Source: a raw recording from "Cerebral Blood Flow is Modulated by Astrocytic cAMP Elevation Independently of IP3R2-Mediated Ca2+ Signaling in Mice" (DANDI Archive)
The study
The authors ask whether a rise in cAMP in mouse cortical astrocytes changes blood vessel diameter, and whether that needs calcium release through the IP3 receptor type 2. Other recordings use a blue-light-driven cAMP-making enzyme (bPAC), astrocyte calcium or labelled plasma; startle, whisker stimulation, control mice and IP3R2 knockouts serve as comparisons.

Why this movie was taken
It is one of several startle-session recordings, not chosen for what it shows and possibly uneventful. Male C57BL/6j mouse, about 20 weeks, ketamine-xylazine anaesthesia; somatosensory cortex from above, one-photon macroscope. Membrane-bound Pink Flamindo in astrocytes brightens as cAMP rises; vessels are dark, single cells not resolved. Left: fluorescence, fixed contrast. Right: smoothed change from the first 30 s, -3% (black) to +3% (white), mid-grey none. Recorded at 5 frames/s; 10 raw frames are averaged per movie frame (2 s), 0 to 370 s. Startle times and spatial scale are not recorded. Each pixel's slow trend is removed from the right panel only, so slow real changes may be lost there; motion is not corrected. Blood volume, movement and bleaching also change brightness.

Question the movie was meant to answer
Does the astrocyte cAMP signal change during a startle session under anaesthesia, and if so when and where?

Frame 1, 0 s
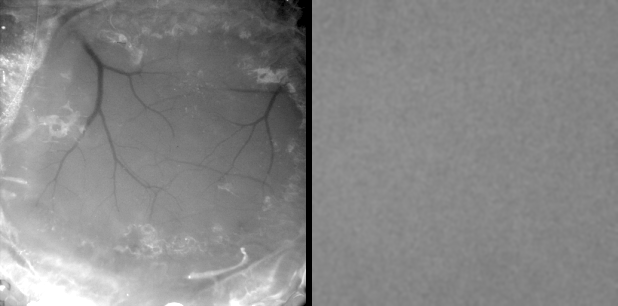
The astrocytes of the somatosensory cortex are at their starting cAMP level, with no region standing apart: the change map is almost uniform and close to zero. That is partly by construction, since this moment belongs to the 30 s baseline, so it says nothing about absolute cAMP.

Astrocytes tile the cortex and wrap its vessels with endfeet. Membrane-bound Pink Flamindo reports their cAMP, pooled here over many cells and blurred by scattered light. The branching surface vessels, which feed or drain this tissue, stand out because haemoglobin absorbs light and they lack sensor; arteries and veins cannot be told apart securely. The bright patches and rim are probably meninges, bone or window-edge tissue rather than astrocytes with high cAMP.

In awake mice, startle by air puff drives noradrenergic axons and astrocyte calcium, but one study found no detectable cAMP rise; cAMP needed more than 10 s of noradrenergic drive, acted through beta receptors and peaked after about 33 s (PMC6981284). Xylazine, an alpha-2 agonist, probably quiets locus coeruleus neurons too, so a weak or absent cAMP response would not be surprising. A noradrenergic rise should be broad, slow and lasting; dilating vessels would instead absorb more light and darken the tissue.

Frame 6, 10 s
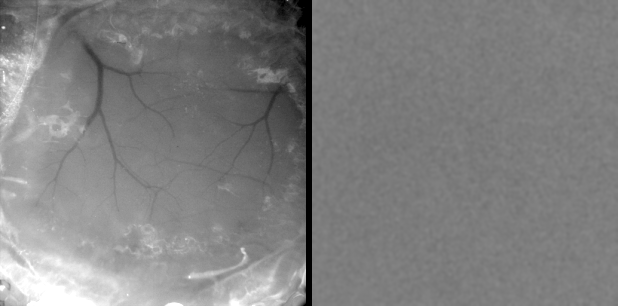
The astrocytes stay at their resting cAMP level, with no response that can be separated from baseline fluctuation. Pink Flamindo brightness sags by only a few tenths of a percent across the field. The sag is uneven in time, with a partial recovery around 6 s, and no patch of cortex leads it or stands apart.

A drop in astrocyte cAMP is an unlikely cause, because the dimming extends over the bright non-cortical rim as well as the tissue between vessels. Early bleaching or a small change in illumination is more probable, though a slight global rise in blood volume could contribute over the cortex.

The surface vessels keep their calibre, and their outlines do not appear in the change map, so neither marked dilation nor brain movement is evident. This steadiness fits quiet noradrenergic input under ketamine-xylazine, but it does not test it: no startle is known to have occurred yet, and these seconds still belong to the reference period.

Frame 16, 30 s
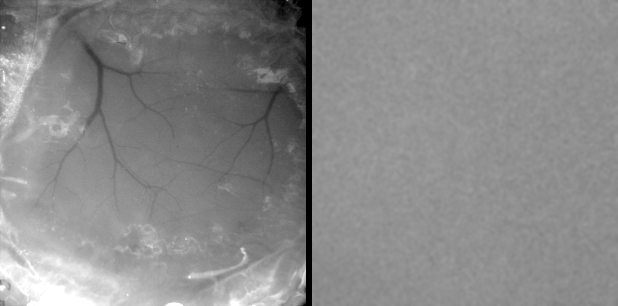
The astrocytes show no convincing cAMP change up to about 26 s; then Pink Flamindo brightness rises by roughly half a percent across almost the whole field by 30 s. That step is larger than the preceding flicker, but it has no clear starting point or spreading front.

A startle-evoked noradrenaline release could raise astrocyte cAMP this broadly, but cAMP usually climbs over tens of seconds, and this rise also covers the rim, at about 0.3% against 0.4% in cortex in its two brightest corners. That points largely to a shared cause such as illumination. A small fall in blood volume, with less haemoglobin absorbing light, could add the extra gain over cortex.

The larger vessel's trunk supports that addition weakly: at 28 and 30 s it is brighter than its surroundings by about 0.05 to 0.1%, though this is close to invisible in a single frame. Calibre does not visibly change, and the vessels stay in place, so brain movement is unlikely. Whether the rise persists and strengthens in cortex relative to rim will help separate these causes. The earlier dimming did not continue, so bleaching now explains it less well than a reversible fluctuation.

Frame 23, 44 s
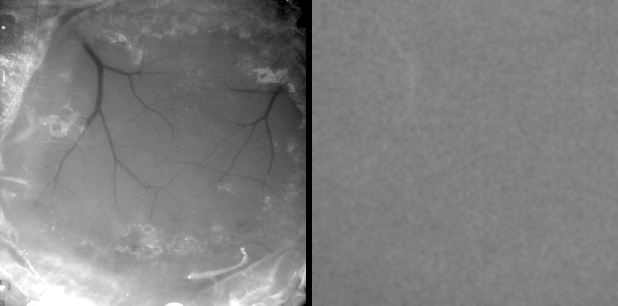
The astrocytes do not sustain the brightening seen at 30 s. Pink Flamindo stays about 0.4% up until 36 s, is lower by 40 s, partly recovers at 42 s and is close to baseline at 44 s. The swing involves cortex and rim together, with no centre or front, though at 44 s the brightest rim has already fallen slightly below baseline while cortex has not. A lasting noradrenaline-driven cAMP rise therefore becomes less likely, and an illumination fluctuation, with a small blood-volume change over cortex, more so.

The clearest feature is vascular. The larger branching vessel is now plainly brighter than its surroundings along its trunk and a daughter branch at 36 s, by roughly 0.1 to 0.2%; the trace weakens at 40 s and returns at 42 and 44 s. The smaller tree brightens more faintly at 36 and 38 s, at the edge of what a single frame can show. Less haemoglobin in the light path, from slight narrowing or a change in filling or oxygenation, could cause this in both trees. Sideways movement fits poorly, since the vessels stay in place. Endfoot cAMP cannot be resolved from this signal.

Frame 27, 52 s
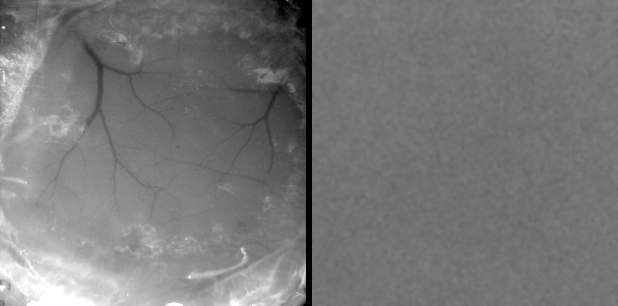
The astrocytes still give no sustained cAMP response. Pink Flamindo brightness in cortex sits within about 0.05% of baseline at 46 and 48 s, then falls to roughly 0.25% below by 50 s and 0.35% below at 52 s. No focus or front appears. The brightest rim had already dipped to about 0.2% below at 46 s, so cortex falls further in this step. Shared illumination drift remains likelier than cAMP breakdown, which would be slower, with returning blood over cortex a reasonable addition.

The larger vessel's bright trace strengthens at 48 s along its trunk and a daughter branch, then more than halves as the field dims. The smaller tree brightens weakly at 48 and 52 s, so the cause is probably common to both. Brief loss of haemoglobin from the light path, by slight narrowing or altered filling, would fit, as in spontaneous vasomotion. Stray light explains it less well: the trace is strong at 48 s while the field is only at baseline. No change in calibre is visible, so narrowing remains a guess.

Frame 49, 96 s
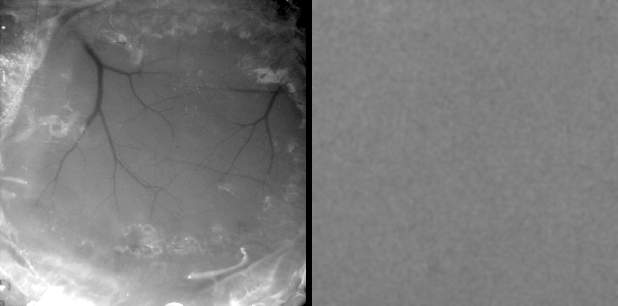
The astrocytes pass these 44 s without a detectable cAMP response. Pink Flamindo brightness in cortex stays mostly 0.25 to 0.45% below baseline from 52 to 90 s, lifting briefly to about 0.15% below at 78 s, then returns to about baseline by 96 s. This last rise is recovery from the dip rather than a climb above rest, and cortex and rim make it together, with no front or responding patch.

The dip has lasted longer than the earlier swings, so a modest fall in cAMP or a small, sustained rise in blood volume could contribute over cortex, where it ends about 0.1 to 0.2% deeper than in the rim. Neither explains the larger part that the rim shares, so a shared illumination shift remains likelier. Slow-trend removal also makes a small, lasting offset hard to interpret.

The larger vessel's bright trace does not clearly return after about 58 s and no calibre changes, so there is no support here for continuing rhythmic vasomotion. Nothing indicates a startle-evoked noradrenaline release, although without stimulus times its absence cannot be called a failed response.

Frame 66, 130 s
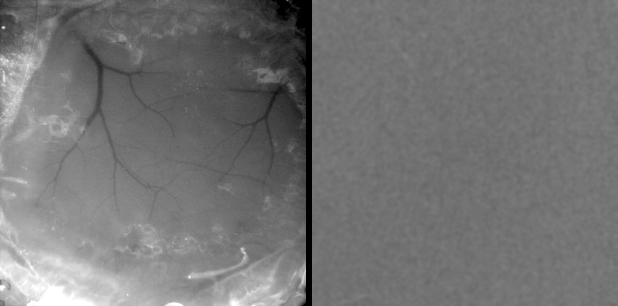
The astrocytes still show no sustained cAMP response; they pass through another small, reversible swing in brightness. Pink Flamindo slips about 0.2 to 0.3% below baseline at 108 to 110 s, returns to about baseline by 118 to 124 s, then sits roughly 0.3% below it at 130 s. That matches the earlier dips in size, and cortex and rim again dim together without a focus or front. A noradrenergic response should instead raise the signal over the cortex. A fall in cAMP is possible but needless as an explanation; illumination drift, perhaps with slightly more blood in the tissue, remains likelier.

The larger vessel's trunk leaves a faint bright trace at 108 and 110 s, and a weaker one at 130 s, both dimmer moments, with only a weak match in the smaller tree. A trace in a dim field counts further against stray light. It also does not fit a uniform rise in blood, since the vessels absorb less just when the tissue is slightly darker. Slight narrowing or altered filling could produce it, but calibre does not visibly change.

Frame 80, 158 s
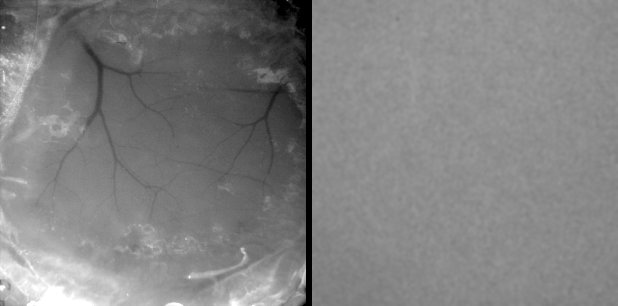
The astrocytes may be starting a cAMP rise, but so far the signal is a single brief step. Pink Flamindo brightness wavers below baseline, reaching about 0.4% below at 132 to 138 s and again at 152 s, recovers to baseline by 156 s, then steps up to roughly 0.4% above it by 158 s. The step resembles the one at 30 s in size, with no focus or spreading front, and that one faded within about 14 s.

Unlike the earlier swings, this step is strongly uneven. Cortex and the rim around the larger vessel gain 0.3 to 0.4% in the last 2 s, while the brightest rim, away from the vessel trunks, gains only about 0.15 to 0.2%. Shared illumination alone therefore explains it poorly. Reduced blood volume fits the speed better than cAMP, which noradrenaline raised over tens of seconds in awake mice (PMC6981284). A noradrenergic response should persist or grow in the cortex.

The larger vessel's trunk again leaves a bright trace at 158 s, with no visible change in calibre, as expected if less haemoglobin lies in the light path.

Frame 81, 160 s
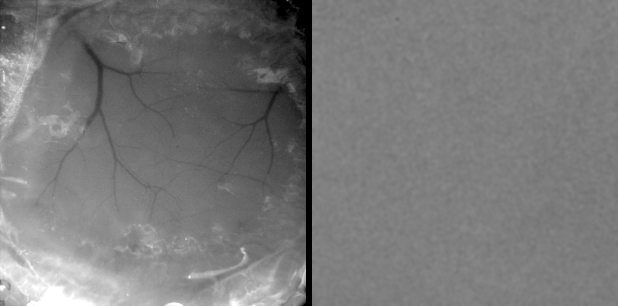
The astrocytes were not starting a lasting cAMP rise, so the possibility I raised at 158 s is now unlikely. Pink Flamindo brightness in cortex falls from roughly 0.4% above baseline to about baseline within one 2 s step, with no patch of cortex staying raised. After noradrenergic stimulation, astrocyte cAMP would be expected to decline over many seconds as phosphodiesterases break it down.

The fall is not shared evenly. Cortex and the rim around the larger vessel lose about 0.3 to 0.4%, but the brightest rim, which had gained least, loses only 0.1 to 0.2%. A pulse mainly over the vascularised tissue that comes and goes within about 4 s fits a quick change in blood volume better than a change in lamp output alone, perhaps from a breath or a blood-pressure shift; nothing here records either.

The larger vessel's faint bright trace along its trunk disappears in the same step, and its calibre does not visibly change. This agrees with haemoglobin briefly leaving and returning, and is faster than slow vasomotion, which typically takes about ten seconds per cycle.

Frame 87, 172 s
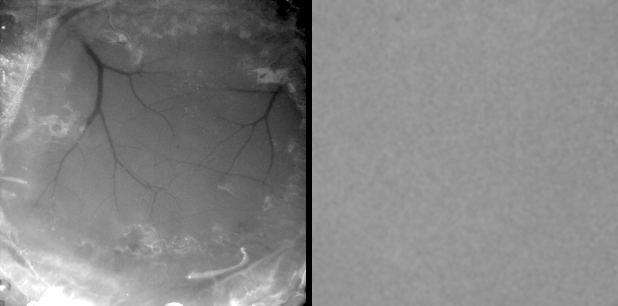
The astrocytes may be entering a broad cAMP rise, but this brightening is still no larger than the swings that faded after 30 and 158 s. Pink Flamindo stays near baseline to 164 s, wavers slightly above it at 166 and 168 s, then climbs in two similar steps to about 0.25% at 170 s and 0.5% at 172 s, across cortex and rim, with no focus or front. One rim corner lags by 0.1 to 0.2% at 166 to 170 s but has caught up by 172 s, so the cortex no longer leads. That even spread differs from the brief step at 158 s. Shared illumination is therefore likelier here than noradrenergic cAMP production, with reduced blood volume a possible addition over cortex; persistence in cortex would change that.

The larger vessel's trunk is faintly brighter than its surroundings from 164 to 168 s, near baseline, and not clearly so at 172 s, the brightest moment. The vessel signal and the field brightness thus come apart, which counts against stray light. Slight narrowing or altered filling could cause the trace, although vessel calibre does not visibly change.

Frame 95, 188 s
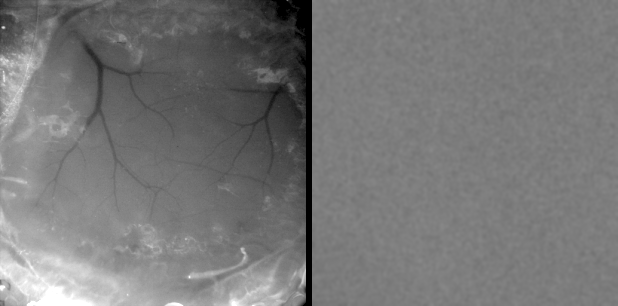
The astrocytes do not turn the brightening at 172 s into a lasting cAMP rise. Pink Flamindo brightness eases to roughly 0.35% above baseline by 174 s, recovers to about 0.45% at 180 to 182 s, slips again by 186 s, then falls to about baseline or just below within the last 2 s. The plateau of about 14 s is long enough for a small, brief cAMP rise to be conceivable. The ending argues against it: cortex and rim lose the signal together, whereas phosphodiesterases would be expected to bring cAMP down more gradually. The cortex never pulls ahead of the rim, so shared illumination remains likelier. A quick return of blood volume could add to the drop over cortex.

The dimming is slightly deeper toward the smaller vessel tree at 186 and 188 s, but the difference is near noise and has no clear front. Neither tree leaves a clear trace or visibly changes calibre, so the fluctuation gives no sign of marked vasomotion or brain movement.

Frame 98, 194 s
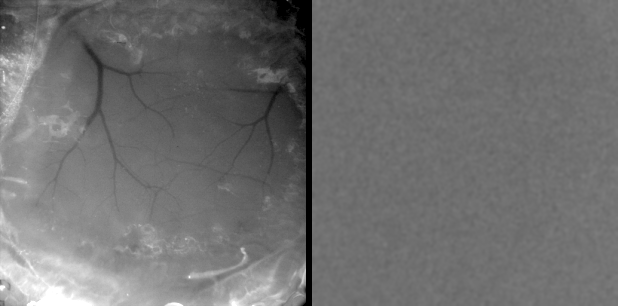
The astrocytes still show no cAMP rise; the cortex instead dims further, continuing the fall that ended the 172 to 186 s plateau. Pink Flamindo brightness drops from about baseline at 188 s to roughly 0.2 to 0.3% below it at 190 s, holds at 192 s, then slips to about 0.4% below by 194 s. That is within the range of the earlier dips.

Cortex and most of the rim fall together without a focus or front, and one rim corner dims slightly less. An illumination shift therefore remains the likeliest main cause. More blood in the cortex, absorbing more light, could add to it, and a fall in cAMP is possible but not needed.

The slightly deeper dimming near the smaller vessel tree at 188 s does not grow: the tissue around the larger tree has now caught up, so a local response there is unlikely. Neither tree leaves a clear trace or visibly changes calibre, so there is no direct sign of dilation.

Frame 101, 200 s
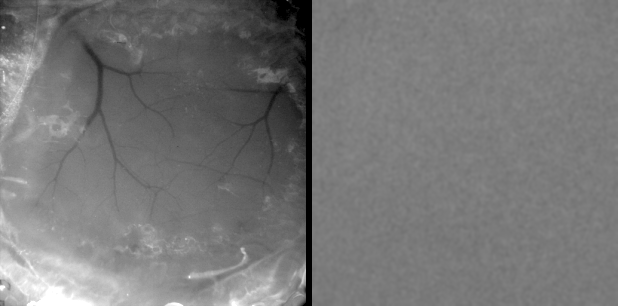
The astrocytes return to their reference signal level, with no cAMP rise above rest. Pink Flamindo brightness holds at roughly 0.4% below baseline through 196 s, edges up by 198 s at most slightly, then regains about baseline by 200 s, so nearly all the recovery falls within one 2 s step. Cortex and rim recover together, without a focus or front.

Synchronous, abrupt recovery after a dip of about 10 s again fits an illumination fluctuation better than renewed cAMP production. The gain is perhaps slightly smaller toward the brightest rim, away from the vessel trunks, so a small loss of blood volume from the cortex could add to it, but the difference is close to noise.

Neither vessel tree leaves a clear trace or visibly changes calibre, so constriction has no direct support. Only brightness that climbs past baseline and persists in cortex would suggest a noradrenergic response.

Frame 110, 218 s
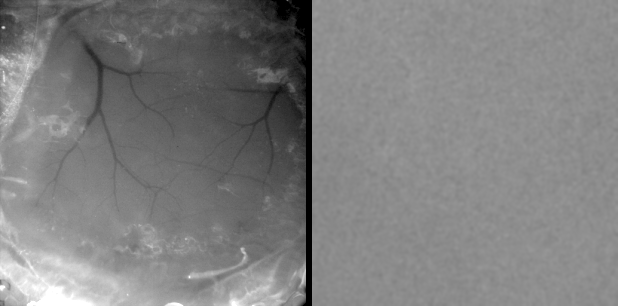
The astrocytes end this interval with a broad Pink Flamindo brightening, still too small and too recent to call a cAMP response. The return to baseline at 200 s did not hold: brightness drops to roughly 0.3% below by 204 s and recovers slowly to about 0.1% below by 210 to 212 s. It then passes baseline in one step at 214 s, pauses, and steps again to about 0.35% above at 218 s.

The climb takes about 14 s overall, closer to the pace expected of noradrenaline-driven cAMP production than the earlier single steps. However, most of it comes in two separate 2 s jumps of roughly 0.2%, its first part only reverses the dip, and its peak matches swings that later faded. Cortex and rim rise together without a focus or front, and the rim reaches nearly the same level, so shared illumination remains likelier, with little room for cAMP or blood volume.

The larger vessel's trunk is, if anything, very slightly brighter than its surroundings at 218 s, close to noise. Calibre does not visibly change, so neither dilation nor constriction has support.

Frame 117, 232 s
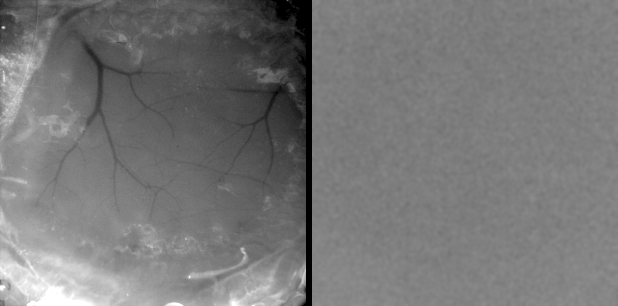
The astrocytes do not hold the brightening seen at 218 s, so that climb was not the start of a lasting cAMP rise. About half of the gain in Pink Flamindo brightness is lost by 220 s. The signal then wavers roughly 0.1 to 0.3% above baseline through 228 s, and in cortex slips to just below baseline by 232 s.

The abrupt first loss is faster than expected if phosphodiesterases were clearing cAMP, so shared illumination remains its likelier main cause. The last loss is different: cortex falls while the brightest rim stays about 0.15% up, leaving a gap of roughly 0.2 to 0.25%. That is the clearest cortical dimming relative to this rim so far. A small return of blood volume would fit, and a minor cAMP decline could add to it, but neither can be separated here.

Both vessel trees are very slightly darker than their surroundings at 222 s, the smaller one also at 220 s. More haemoglobin in the vessels could cause this, but it is too weak to see securely in one frame and calibre does not visibly change.

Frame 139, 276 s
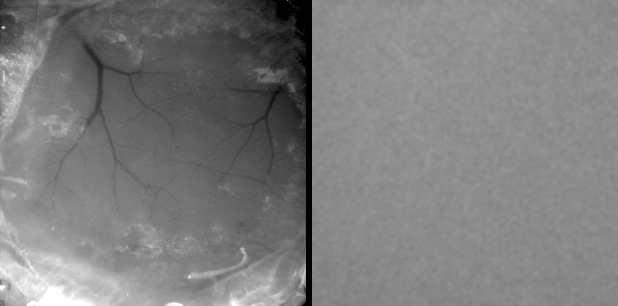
The astrocytes show no sustained cAMP response, only another slow swing in brightness followed by a fresh rise. Pink Flamindo brightness is about 0.2% above baseline at 240 s, eases to baseline by 262 s, dips to roughly 0.3% below by 268 to 270 s, then climbs over about 6 s to 0.35% above by 276 s. The gradual decline from 240 s would suit phosphodiesterases clearing a little cAMP, but it is small, and slow illumination or blood-volume drift is at least as likely. At 240 s the brightest rim is about 0.2% lower than cortex.

The final rise has no front, but it is again uneven: cortex, most of all around the larger vessel, reaches about twice the level of the brightest rim. A fall in cortical blood volume, or the start of a cAMP rise, could add to a shared shift; persistence would favour cAMP.

The larger vessel's upper trunk is faintly bright from 264 s through 276 s, while the field goes from baseline to dim and then bright. That argues against stray light. Slight narrowing or altered filling remains possible, although calibre does not visibly change.

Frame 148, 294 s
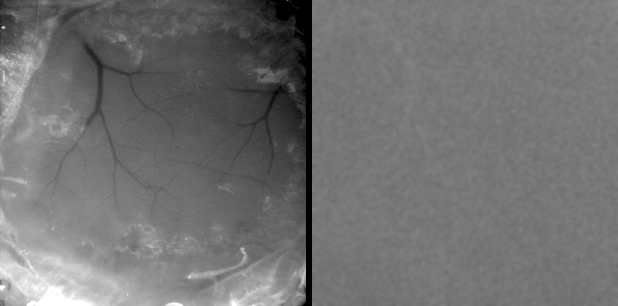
The astrocytes again fail to sustain a cAMP rise. Pink Flamindo brightness peaks at about 0.5% above baseline in cortex at 278 s, eases to about 0.05% by 292 s, then drops to roughly 0.2% below by 294 s. The slow part would suit phosphodiesterases clearing a small cAMP rise, but the last step carries the signal below rest within 2 s.

The peak is not evenly shared: cortex and the rim near the larger vessel reach 0.5 to 0.6% at 278 s, the brightest rim only about 0.25%. This is the strongest cortical excess so far, and it shrinks to 0.1 to 0.15% by 284 s. Illumination drift alone therefore does not suffice; a brief fall in cortical blood volume probably adds to it, and a small, short cAMP rise cannot be excluded.

The larger vessel's trunk and side branch leave some of the clearest bright traces at 278 and 284 s, with none at 280 s and a fainter one lasting to 294 s, when the field is dim. The smaller tree brightens weakly at 278 and 284 s. Less haemoglobin in both trees, by slight narrowing or altered filling, fits better than stray light or sideways movement. Calibre does not visibly change.

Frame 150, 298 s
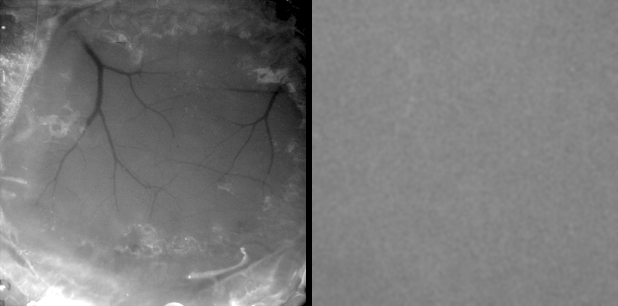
The astrocytes show another quick, reversible brightness swing rather than a recognisable cAMP response. Pink Flamindo brightness is 0.1 to 0.2% below baseline through 296 s, then rises to about 0.2% above it by 298 s, so nearly all the gain falls within one 2 s step. Cortex and rim brighten together without a focus or front. Noradrenaline-driven cAMP production would be expected to build over a longer time, and the level reached is below earlier peaks that faded, so shared illumination remains likelier. The brightest rim only regains baseline, about 0.15 to 0.2% short of cortex, leaving room for a small fall in cortical blood volume or a little cAMP.

The larger vessel stays slightly brighter than its surroundings from 294 through 298 s, though the trace looks broken in single frames and is hard to see at 296 s. With the trace already present from 282 s, this makes an episode of about 16 s. Slight narrowing or altered filling, as in slow vasomotion, could last this long, but calibre does not visibly change.

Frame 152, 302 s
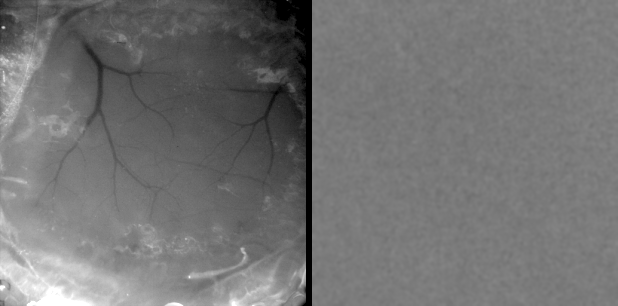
The astrocytes do not build on the brightening at 298 s, so it was not the start of a cAMP rise. Pink Flamindo brightness falls from roughly 0.2% above baseline to about baseline by 300 s, then to perhaps 0.15% below it by 302 s. This undoes the 298 s gain in two similar steps, within the range of earlier swings.

Cortex and rim dim together without a focus or front. The rim corners that gained less at 298 s also lose less, about 0.1% against 0.3% in cortex, so the cortical swing is larger. A little blood volume leaving and returning could add that difference; shared illumination drift remains a likely cause of the rest, and cAMP breakdown is not needed.

The larger vessel's trace is lost over most of its length at 300 s, and only a faint bright patch near its upper trunk is visible at 302 s. Its loss as the cortex dims fits haemoglobin returning to the light path, but calibre does not visibly change and the coincidence does not prove it.

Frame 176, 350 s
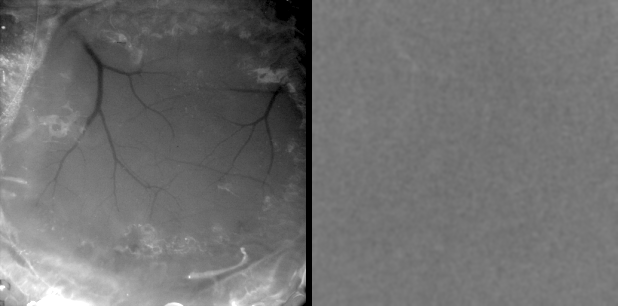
The astrocytes again show no sustained cAMP response. Pink Flamindo brightness stays 0.1 to 0.3% below baseline from 302 to about 336 s, touches baseline at 338 s, hovers just below it to 344 s, and falls to roughly 0.3% below by 350 s. It never clearly rises above rest.

At 334 s the tissue around the larger vessel tree is slightly less dim than that around the smaller one, and the adjacent rim shares this. The gradient is shallow and gone by 338 s, so it is no sign of a regional cAMP rise.

The main event is vascular. At 338 s the larger vessel's trunk brightens abruptly along most of its length, about as strongly as at any time so far, while cortex steps up by about 0.2% and the brightest rim by about half as much. Both are largely gone by 340 s. The smaller tree brightens faintly with it. A weaker trace returns at 344 s and remains on the upper trunk to 350 s as the field dims. Haemoglobin briefly leaving both trees fits this better than stray light, and the vessels stay in place. The cause, perhaps a breath, a blood-pressure change or slight narrowing, is not recorded, and calibre does not visibly change.

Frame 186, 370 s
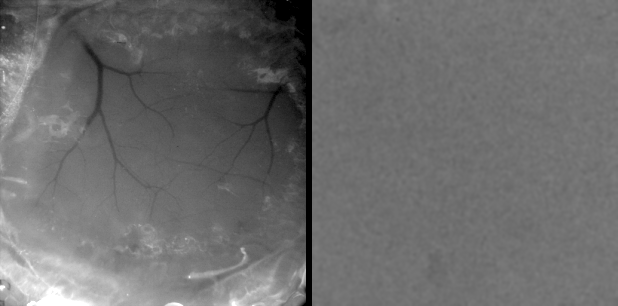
The astrocytes end the recording without a recognisable cAMP response. Pink Flamindo brightness recovers partly from the 350 s dip, to about 0.2% below baseline at 354 to 356 s, then drifts down to roughly 0.4% below by 370 s. Cortex and rim sink together without a focus or front, so illumination drift, perhaps with slightly more blood in the cortex, remains likelier than cAMP breakdown.

The larger vessel's bright trace is gone by 352 to 354 s and does not clearly return. Calibre does not visibly change, so slight narrowing and altered filling or oxygenation stay undecided.

A small, faint dark patch at the cortical edge, away from the vessel trunks, is visible by 364 to 366 s and again at 370 s. The same spot darkened near 92 s, so it is a recurring feature; fluid or blood under the window is possible.

Across the movie, no cortical rise persists. Brief ones at 158 and 278 s exceed the brightest rim, but they are too fast or too vessel-linked to read as cAMP. That fits suppressed noradrenergic drive under ketamine-xylazine, but startle need not raise astrocyte cAMP even in awake mice (PMC6981284). Without startle times, and with slow trends removed, the movie cannot show that astrocytes failed to respond.

